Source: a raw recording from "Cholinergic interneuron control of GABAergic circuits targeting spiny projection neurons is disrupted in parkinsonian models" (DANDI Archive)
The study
The authors compare striatal circuits in healthy mice and Parkinson's disease models, asking how cholinergic interneurons, which release acetylcholine, act on GABAergic interneurons that regulate spiny projection neurons.

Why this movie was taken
It is one of many repeated trials imaging electrically evoked acetylcholine release in control and model mice; it was not picked for what it shows. This is a Parkinson's model mouse (male C57BL/6; keyword dopamine depletion; mouse 2 of its group, slice 3, field 1, trial 1). A live 280 µm sagittal slice was imaged by two-photon at 920 nm. GRAB-ACh3.0, a membrane sensor, brightens when it binds extracellular acetylcholine. Left: fluorescence, fixed contrast. Right: dF/F against the 3 s before the pulse, black -20%, white +150%. One electrical pulse is logged at 4.95 s, from a bipolar electrode outside the field. The clip runs 0 to 9.967 s, 195 frames, about 51 ms apart. The scanned disc is 50 µm across (0.13 µm pixels); black corners and central dot are unscanned. Frames are smoothed in time (1-2-1) and space, so onset is slightly blurred; fine flicker is photon noise. Motion and bleaching are uncorrected. Any drug in this trial is not stated. No structures are labelled.

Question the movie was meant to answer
Does the acetylcholine signal change around a single pulse in this model's striatum, and if so when, where, how much and for how long?

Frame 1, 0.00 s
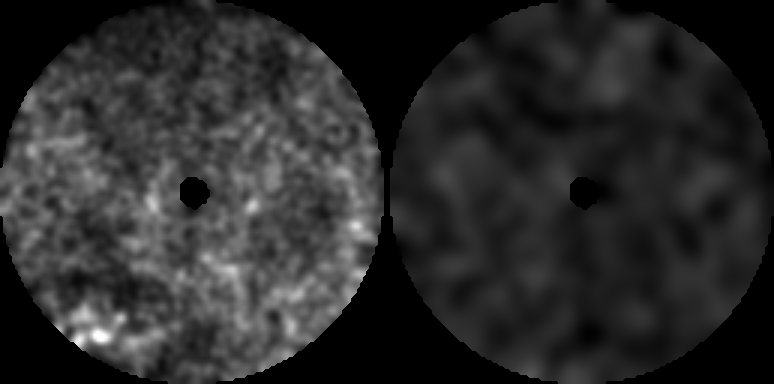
Striatal neuropil fills this field, a dense weave of spiny projection neuron dendrites, interneuron processes and incoming axons. Acetylcholine here comes mainly from cholinergic interneurons, a small percentage of striatal neurons whose highly branched axons reach nearly everywhere. In slices they typically fire spontaneously, and acetylcholinesterase clears what they release within a fraction of a second or so. Released acetylcholine excites several GABAergic interneurons through nicotinic receptors and tunes projection neurons and terminals through muscarinic ones. Dopamine normally restrains cholinergic interneurons through D2 receptors, so its depletion could alter release, though one trial without a control cannot show that. The coming pulse should excite local axons, including cholinergic ones, and test how much acetylcholine they release and how long it lasts.

For now the tissue is unstimulated. GRAB-ACh3.0 lights a fine, uneven mesh, as expected for a sensor on the membranes of thin processes. Its brighter clumps, including one at the field's edge, could be denser sensor membrane or autofluorescent material; dF/F divides out any steady brightness, so it cannot tell these from steadily high acetylcholine. Relative to the later pre-pulse baseline, dF/F averages only about 2-3%, with weak mottling that noise can explain. Extracellular acetylcholine is therefore probably close to its resting level, though that level need not be zero.

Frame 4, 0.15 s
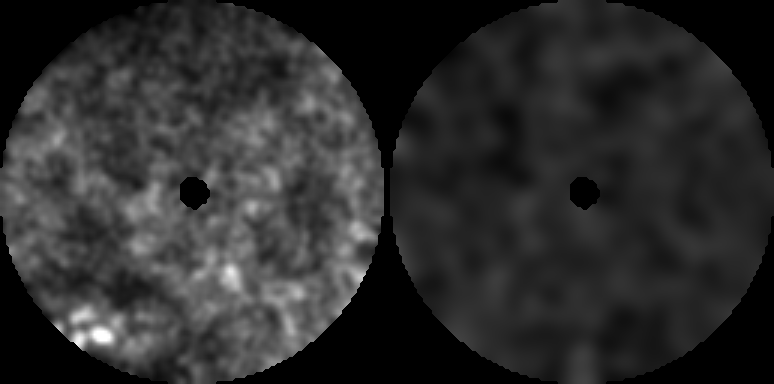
The neuropil stays at rest, with no release event that GRAB-ACh3.0 can resolve in these 0.15 s. The faint lighter and darker patches in dF/F shift from one frame to the next without growing or spreading, and a small lift at the field's edge is already fading, so photon noise explains them better than acetylcholine. The field as a whole reads about 4% above the later pre-pulse baseline, an even offset rather than a local event. The bright clump near the border persists without a matching rise in dF/F, but steady brightness cancels there, so its nature stays open: dense sensor membrane or autofluorescent material.

Quiet here does not mean the cholinergic interneurons are silent. At the few spikes per second typical of these cells in other slice work, so short a window could fall between spikes, and scattered release from a few axons, quickly cut down by acetylcholinesterase, could be lost in the flicker. Steady tonic acetylcholine would also be hidden, because dF/F counts it as baseline.

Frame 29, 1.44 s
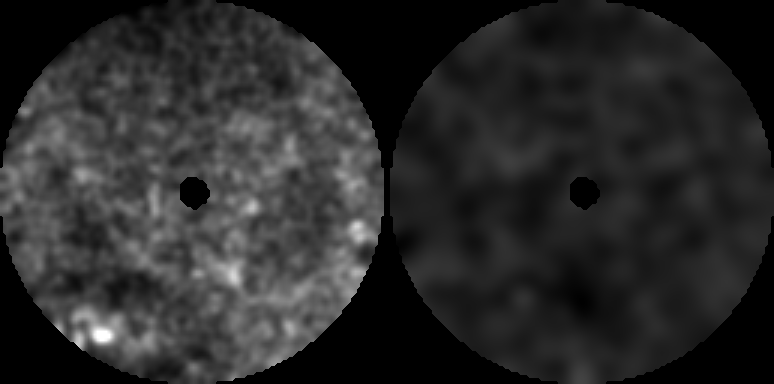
The neuropil still shows no acetylcholine transient above noise by 1.44 s. GRAB-ACh3.0 keeps the same mesh and the same dense clump near the border, and the faint dF/F patches, lighter and darker alike, appear in a new place each time and match no process in the mesh.

This longer quiet stretch weakens the idea that the window was simply too short. At a few spikes per second, a typical cholinergic interneuron would probably have fired several times by now. Either few axons in this 50 µm field belong to active cells, or their spikes are unsynchronised and each bouton's release is too small and too quickly hydrolysed by acetylcholinesterase to beat the photon noise. Asynchronous release of that kind would merge into a steady tone that dF/F counts as baseline. What the field lacks so far is a synchronous release by many axons, which is what the pulse should test.

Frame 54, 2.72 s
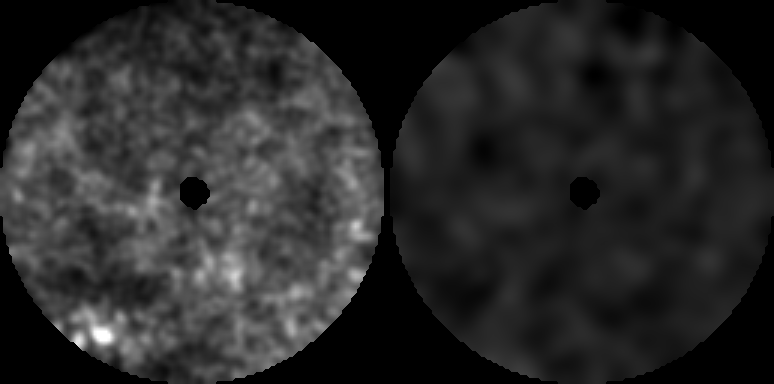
The neuropil remains at rest through 2.72 s, with no acetylcholine transient above noise. Small lifts and dips in dF/F last no longer than neighbouring frames and do not spread as released transmitter would, so photon noise still explains them best.

From about 1.95 s the tissue is inside the window that defines the dF/F baseline, so an average near zero is now partly built in, although a brief burst would still stand out. The earlier frames lay outside that window, and they show that the field has been sliding slowly, from about 4% at the start to roughly 0-2% now. The fall is gradual and shared by the whole field, and control and model trials of this set slide in the same way, so bleaching of GRAB-ACh3.0 or settling of the recording is more likely than falling acetylcholine. Release and hydrolysis by acetylcholinesterase are probably in balance, but a relative measure cannot say whether that balance sits at a high or low tone, which matters in a dopamine-depleted striatum. The mesh and the bright clump near the border hold their positions, so the slice is steady enough to compare before and after the pulse.

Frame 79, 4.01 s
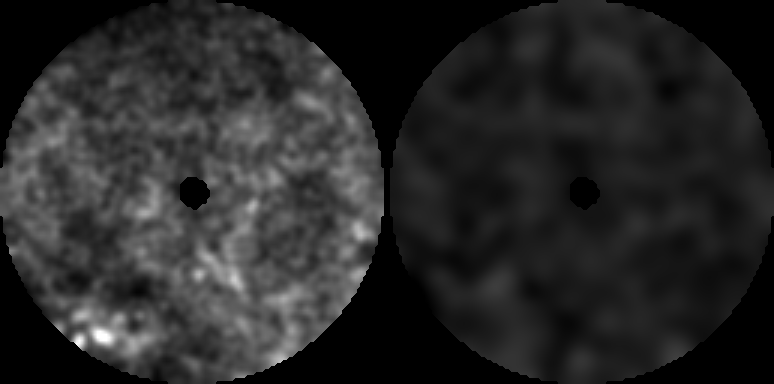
The striatal neuropil stays at rest through 4.01 s, about 0.9 s before the pulse, and acetylcholine shows no transient above noise. The dF/F patches rearrange between frames without recurring at one site, so no bouton or axon stands out as a repeated release site. That favours a steady balance of release and hydrolysis, or release too small to resolve, over synchronised spontaneous bursts.

GRAB-ACh3.0 also hints at the tissue's layout. A rounded dim area roughly 10 µm across, edged by brighter mesh, recurs beside the centre. It is probably the cell body of a spiny projection neuron, the commonest striatal neuron, whose interior would hold little surface sensor, though a vessel or a patch of weak expression could look similar. If so, acetylcholine should be reported mainly from the surrounding processes, and a dim spot there after the pulse need not mean that acetylcholine is absent.

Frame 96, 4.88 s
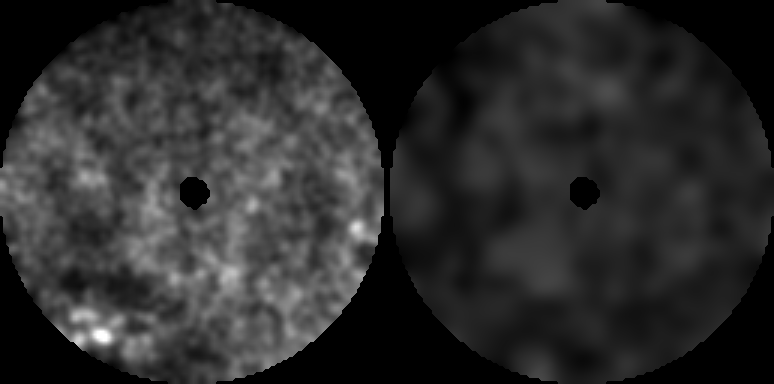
The striatal neuropil stays at rest until at least 4.83 s, with release and hydrolysis of acetylcholine still apparently balanced. At 4.88 s, just before the logged pulse, GRAB-ACh3.0 shows a faint lift: the field average goes from about -1% to 4%, with the strongest patch near 20%. The step is several times the earlier frame-to-frame flicker of the average, so noise is unlikely. It lies mostly in the inner part of the disc and is absent from the outer neuropil and the bright clump.

This is not good evidence that axons released acetylcholine before the pulse. The temporal smoothing mixes in part of the next frame, whose scan probably spans 4.95 s, and control and model trials of this set show the same small lift in the same frame, so it is most likely the first trace of evoked release leaking backward. Spontaneous synchronous release landing on that one frame in every trial would be an unlikely coincidence. If cholinergic axons have been recruited, the signal should climb steeply over the next frames. The rounded dim area beside the centre persists, which fits a cell body but does not prove it.

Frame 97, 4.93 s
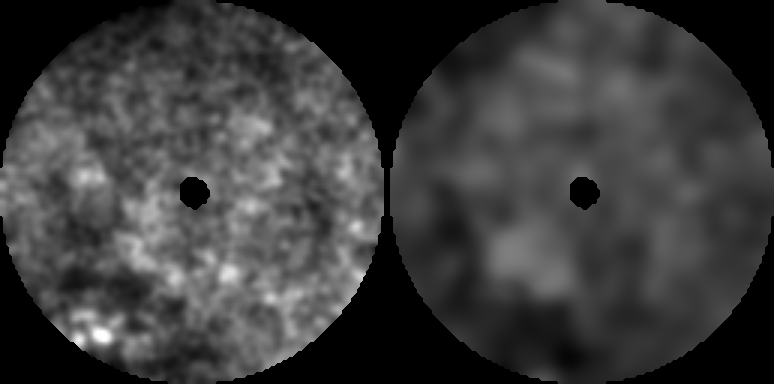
Cholinergic axons are probably now releasing acetylcholine together in response to the pulse. GRAB-ACh3.0 rises across most of the field within one frame, from a field average of about 4% to about 22% dF/F, with patches near 50-60%. No earlier fluctuation was this broad or this large. The previous frame's faint lift has grown rather than vanished, so it looks like evoked release blurred backward; the smoothing also means 4.93 s does not show release preceding the 4.95 s pulse.

The pulse probably triggers spikes in many cholinergic axons, opening calcium channels at their boutons and fusing vesicles nearly at once. The inner neuropil reads about 30-35% and the margin only about 14%, but this is not a wave spreading outward: every control and model trial of this set starts in the same centre-first order, so the scan probably reads the margin earlier in each frame, closer to the pulse. A rise within one scan fits many scattered release sites better than diffusion from one. The strongest patch, in the neuropil between the scan centre and the bright clump, exceeds other tissue at the same distance from the centre, which could reflect local axon density, sensor coverage or noise. One frame cannot yet give the peak.

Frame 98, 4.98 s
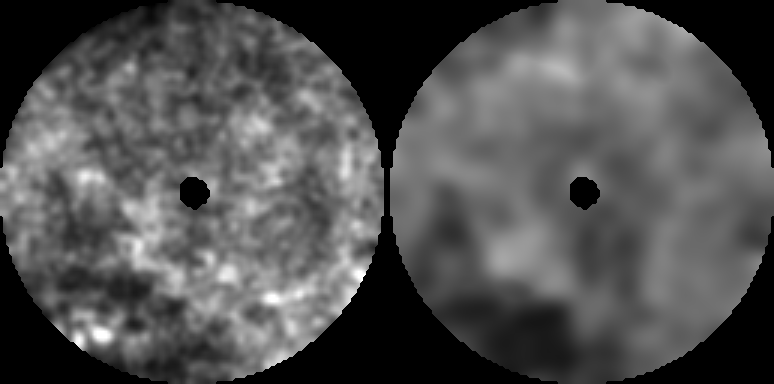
Cholinergic axons have now clearly released acetylcholine together, and the transient is still building. GRAB-ACh3.0 climbs from a field average of about 22% to about 47% dF/F in one frame, with the strongest patches near 100%. This supports evoked release over noise. The margin has largely caught up with the centre, as scan timing would predict, and the leading patch has strengthened in place, so many scattered boutons probably fired almost at once, with diffusion filling the short gaps between them. Release from each bouton probably lasts only milliseconds, so the continued rise likely reflects sensor binding kinetics and temporal smoothing.

One region, made up of the bright clump and the tissue right beside it, stays within a few percent of baseline. It is not short of light: its fluorescence is at or above the field average, while the darker strip next to it does respond, by about 30%. A vessel or a place without sensor should look dark, so autofluorescent material, or sensor held inside a cell away from extracellular acetylcholine, fits better. Locally sparse release is also possible.

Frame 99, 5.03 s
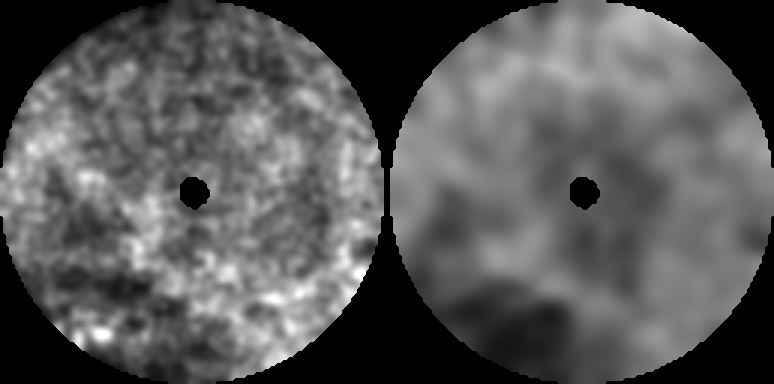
The acetylcholine transient is at or near its peak, roughly 0.1 s after the pulse. GRAB-ACh3.0 averages about 54% dF/F over the field, up from 47%, with much of the neuropil at 55-65%. Outer neuropil on several sides gains about 12-14 points, while tissue around the centre holds near 40% and the earlier strongest patch eases slightly. Part of this difference is scan order, since the margin also peaks late in other trials of this set. Release from the boutons is probably over, so late sensor binding and local spread are now roughly offset by hydrolysis by acetylcholinesterase and diffusion away, though temporal smoothing also rounds the peak.

The rounded dim area thought to be a cell body reaches about 60%, as much as its surroundings, so sensor on or around it meets acetylcholine normally. The unresponsive region, roughly 13 µm across and including the bright clump, remains near baseline despite strong signal around it. Acetylcholine has had time to spread several micrometres if it escaped hydrolysis, so this favours fluorescence that cannot report extracellular acetylcholine, such as autofluorescence or internal sensor, over locally sparse release alone.

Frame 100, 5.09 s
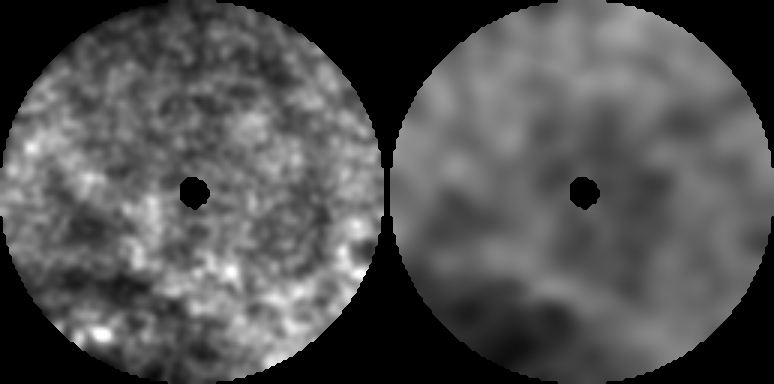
Acetylcholine has probably just passed its peak, and clearance is beginning to outpace new binding about 0.14 s after the pulse. GRAB-ACh3.0 eases from a field average of about 54% to 47% dF/F. The drop is small for one frame, but it is shared by many patches, including the brighter neuropil on both sides of the centre, which fits a field-wide decline better than local flicker. Hydrolysis by acetylcholinesterase, with diffusion away, is the likely cause. Because the sensor must also unbind, free acetylcholine may already have fallen further than the signal shows.

Responses remain uneven: the outer neuropil stays strongest, while tissue around the centre reads about 35%. That weaker zone has lasted several frames, so it is probably more than noise. It does not overlap the suspected cell body, which still reads about 55%, so a soma with little responsive membrane does not explain it. The bright clump and the tissue beside it still stay near baseline.

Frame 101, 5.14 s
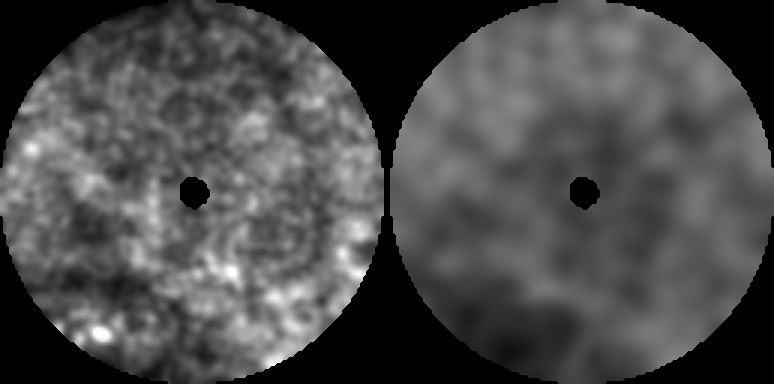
Clearance now outpaces new binding: acetylcholine signal falls for a second frame, from a field average of about 47% to 40% dF/F, so the maximum probably lay near 5.03 s, about 0.1 s after the pulse. The strongest patches dim largely in place instead of spreading outward, which fits acetylcholinesterase hydrolysing transmitter close to many scattered release sites, with diffusion helping. No patch reignites, so the axons show no second synchronous release. Muscarinic autoreceptors on cholinergic axons could be helping to restrain them, but a single pulse alone would also explain that. GRAB-ACh3.0 must unbind before it dims, so this fall sets only a slow limit on clearance.

Tissue around the centre drops to about 25-35%. Its resting fluorescence is not low, and other fields of this set respond about as strongly at the scan centre as elsewhere, or more so, so neither missing sensor nor uneven sampling readily explains the weak zone. Sparser or less recruited cholinergic axons there are a plausible guess, as is sensor that is less exposed. The bright clump and the tissue beside it remain near baseline.

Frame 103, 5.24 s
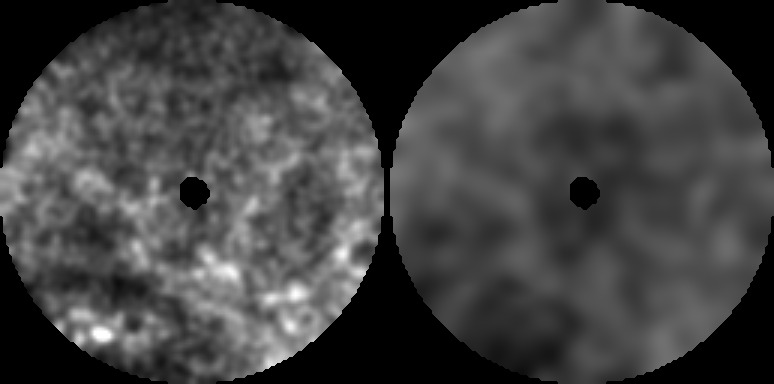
Acetylcholine clearance continues, and the evoked signal has fallen to about half its peak within roughly 0.2 s of that peak. GRAB-ACh3.0 drops from about 40-45% to 25-35% dF/F across much of the neuropil over two successive frames, with no rebound, so the axons show no second synchronous release. The rise took about 0.1 s, so the fall is slower, as expected if brief release is followed by hydrolysis by acetylcholinesterase, diffusion and sensor unbinding. Unbinding probably sets part of this pace, so free acetylcholine may be lower still.

Outer neuropil loses the most signal but remains strongest, while tissue around the centre is down to about 10-20%. Both zones shrink together, which fits a shared clearance process acting on different starting amplitudes. The poorly responsive region beside the dense clump stands out less mainly because its neighbours have dimmed; any lift there is within flicker, so it gives no sign of acetylcholine draining into it.

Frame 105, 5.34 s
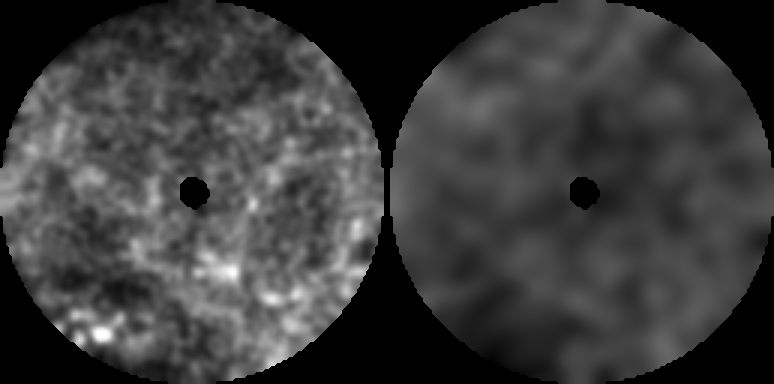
Acetylcholine clearance continues but loses fewer points per frame as the transient shrinks. GRAB-ACh3.0 eases from about 29% to 22% dF/F on average, with some outer patches still near 40%. Since 5.14 s the tissue has lost roughly a quarter of its remaining signal every 0.1 s, which suggests a time constant of about 0.35 s and fits a roughly first-order process: acetylcholinesterase working below saturation, diffusion, sensor unbinding, or a mixture. The trace alone cannot say which sets the pace, but in other striatal slices a ligand that inhibits acetylcholinesterase lengthened the decay of GRAB-ACh signals and tripled their area [PMC13449880], so hydrolysis probably matters.

Patches that look brighter for a frame stay within flicker and do not spread, so the axons show no new synchronous release. The weak central zone is now only about 12-16% above baseline, and its contrast with outer neuropil is fading as both decline. The GABAergic interneurons were probably exposed to a brief nicotinic stimulus, but their response is not imaged here. The region beside the bright clump remains near baseline.

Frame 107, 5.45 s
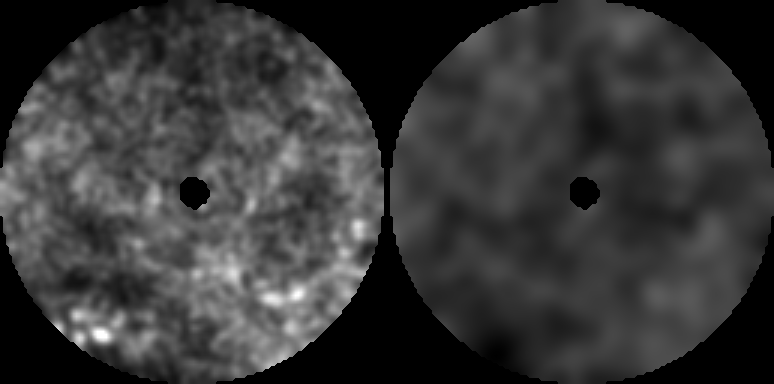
The acetylcholine transient keeps decaying, and about 0.5 s after the pulse the neuropil is approaching its pre-pulse level without having reached it. GRAB-ACh3.0 eases from about 22% to 17% dF/F on average, with a few outer patches nearer 25-30%. That loss is compatible with the roughly 0.35 s time constant suggested earlier. The residual could be lingering acetylcholine or sensor still unbinding after acetylcholinesterase has removed most of the transmitter.

Recovery is uneven. A strip of tissue beside the centre is already near 6%, although it had reached about 44%, not far below the field average, so a smaller starting response alone does not explain its early return. Faster local clearance is one possibility; flicker of about 3 points in so small an area is another. A small spot at the clump dips below baseline; noise, slight movement or bleaching explains that better than acetylcholine falling below its resting level. No patch shows renewed release.

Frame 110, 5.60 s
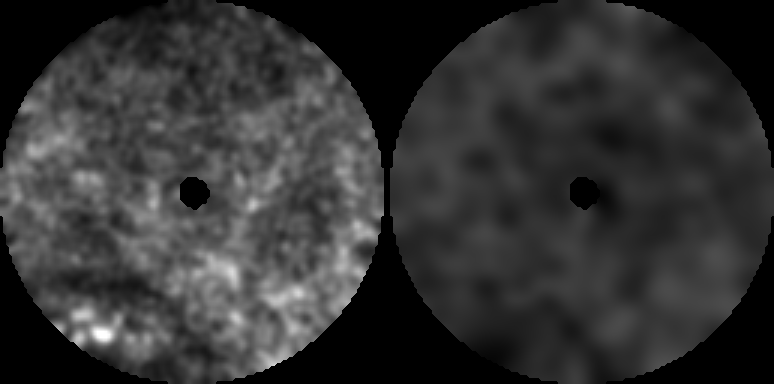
The acetylcholine transient is now in its slow tail: about 0.65 s after the pulse, GRAB-ACh3.0 has slipped only from about 10-20% to 8-15% dF/F across much of the neuropil. That is compatible with the earlier 0.3 s time constant, but the loss is too close to flicker to separate one exponential from a slower late phase. The last few percent could be acetylcholine still escaping acetylcholinesterase, sensor still unbinding, or slight baseline drift.

Outer neuropil beyond the suspected cell body keeps the most signal, about 20-25%, as expected where the response was among the largest. The weak strip beside the centre stays near or slightly below baseline in every frame. Smoothing links neighbouring frames, so noise, small movement or uneven sampling near the scan centre explains this dip better than acetylcholine falling below its resting tone. No patch grows or spreads, so the axons show no renewed synchronous release.

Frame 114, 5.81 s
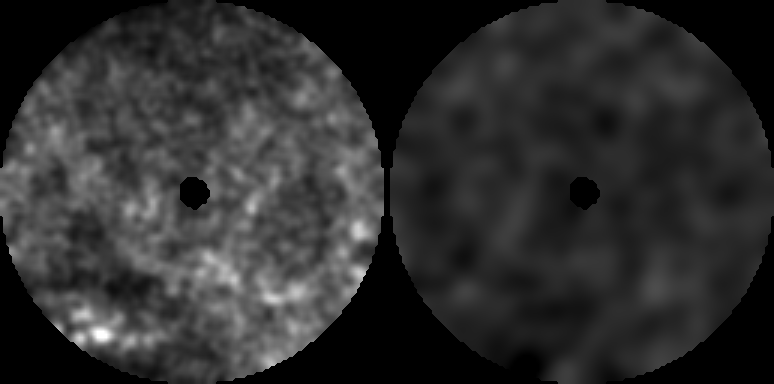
Acetylcholine is almost back to its resting level: about 0.85 s after the pulse, GRAB-ACh3.0 has eased from about 8-15% to roughly 5-10% dF/F across much of the neuropil. The outer neuropil beyond the suspected cell body, the last area to stand out, has faded toward its neighbours. The strongest and weakest responders are therefore converging on a similar low level, as expected if acetylcholinesterase clears transmitter throughout the field rather than leaving pools at particular sites. The small remainder could still be acetylcholine, sensor unbinding or baseline drift.

The dip beside the scan centre has largely filled in, which supports noise or uneven sampling there over a real fall in acetylcholine. A faint streak on the other side of the centre is no larger than flicker, so it is not evidence of renewed release. The axons show no rebound, and the rounded dim area persists unchanged, so the decline does not come from tissue moving out of focus.

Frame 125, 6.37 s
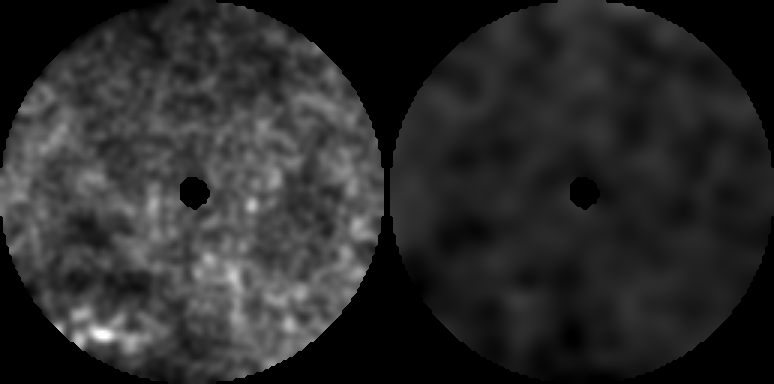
Acetylcholine has returned close to its resting level: by 6.37 s, about 1.4 s after the pulse, GRAB-ACh3.0 reads roughly 0-5% dF/F across most of the neuropil, within the flicker seen before stimulation. The remaining loss since 5.81 s is only a few points, so the frames cannot date the end of recovery precisely or separate the last sensor unbinding from slight drift. Brief lifts in the outer neuropil fade or shift without spreading, giving no sign of renewed synchronous release.

The field also does not settle clearly below baseline; the darker patches, including those near the border, are local and change between frames. In other work, cholinergic interneurons often pause after synchronous activation, partly through dopamine acting on D2 receptors. A pause could lower acetylcholine tone, and dopamine depletion might weaken it, but a small undershoot would be hidden here, and spiking is not recorded.

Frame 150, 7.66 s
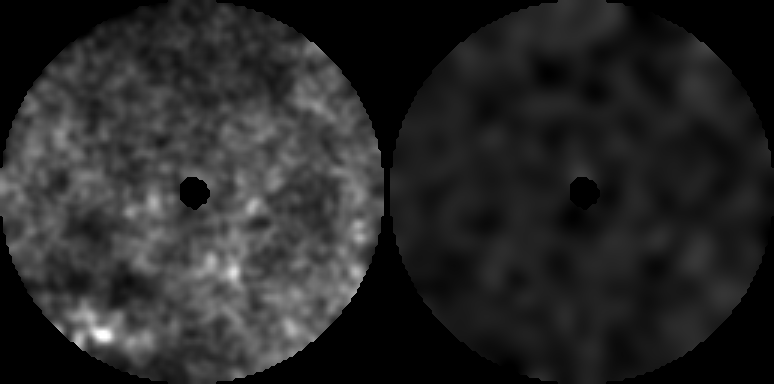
Acetylcholine stays at about its resting level through 7.66 s, 2.7 s after the pulse. GRAB-ACh3.0 reads roughly -1% dF/F across the neuropil, a few points lower than at 6.37 s. A slide of similar pace, about 1 point per second, was already running before the pulse, so bleaching or settling explains this easing more simply than a fall in tone, though a last trace of sensor unbinding may be mixed in. Lifts and dips, including those in the former strong outer neuropil, change place between frames without growing or spreading, so the axons show no delayed or rebound synchronous release.

The return to baseline, with the mesh, suspected cell body and bright clump still in place, argues that the evoked rise was reversible sensor binding rather than movement or lasting tissue damage. Cholinergic interneurons have probably resumed any spontaneous firing by now, but as before the pulse, unsynchronised release would be hidden. One pulse has therefore produced one brief acetylcholine transient, and its size cannot be called abnormal from one trial.

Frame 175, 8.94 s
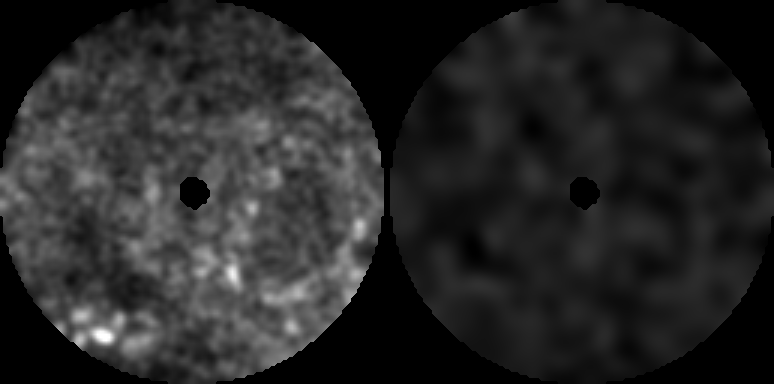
Acetylcholine remains at about its resting level through 8.94 s, 4 s after the pulse, so the circuit shows no delayed release and no lasting change in tone that GRAB-ACh3.0 can resolve. dF/F stays a few points below zero, and its lifts and dips move between frames without growing. A darker patch between the scan centre and the bright clump is equally local and recent, so noise explains it better than a fall in acetylcholine. The slight field-wide lowering since 6.37 s continues at about the pace of the slide seen before the pulse, which points to bleaching or settling rather than reduced release.

The suspected cell body keeps its brighter surround, with no lasting gain in contrast and no matching dF/F rise, so nothing there suggests a focus shift or local acetylcholine. The rim fits sensor on a soma's membrane or in the neuropil around it, but does not identify the cell. Cholinergic interneurons may be firing spontaneously again, with unsynchronised release hidden in the baseline.

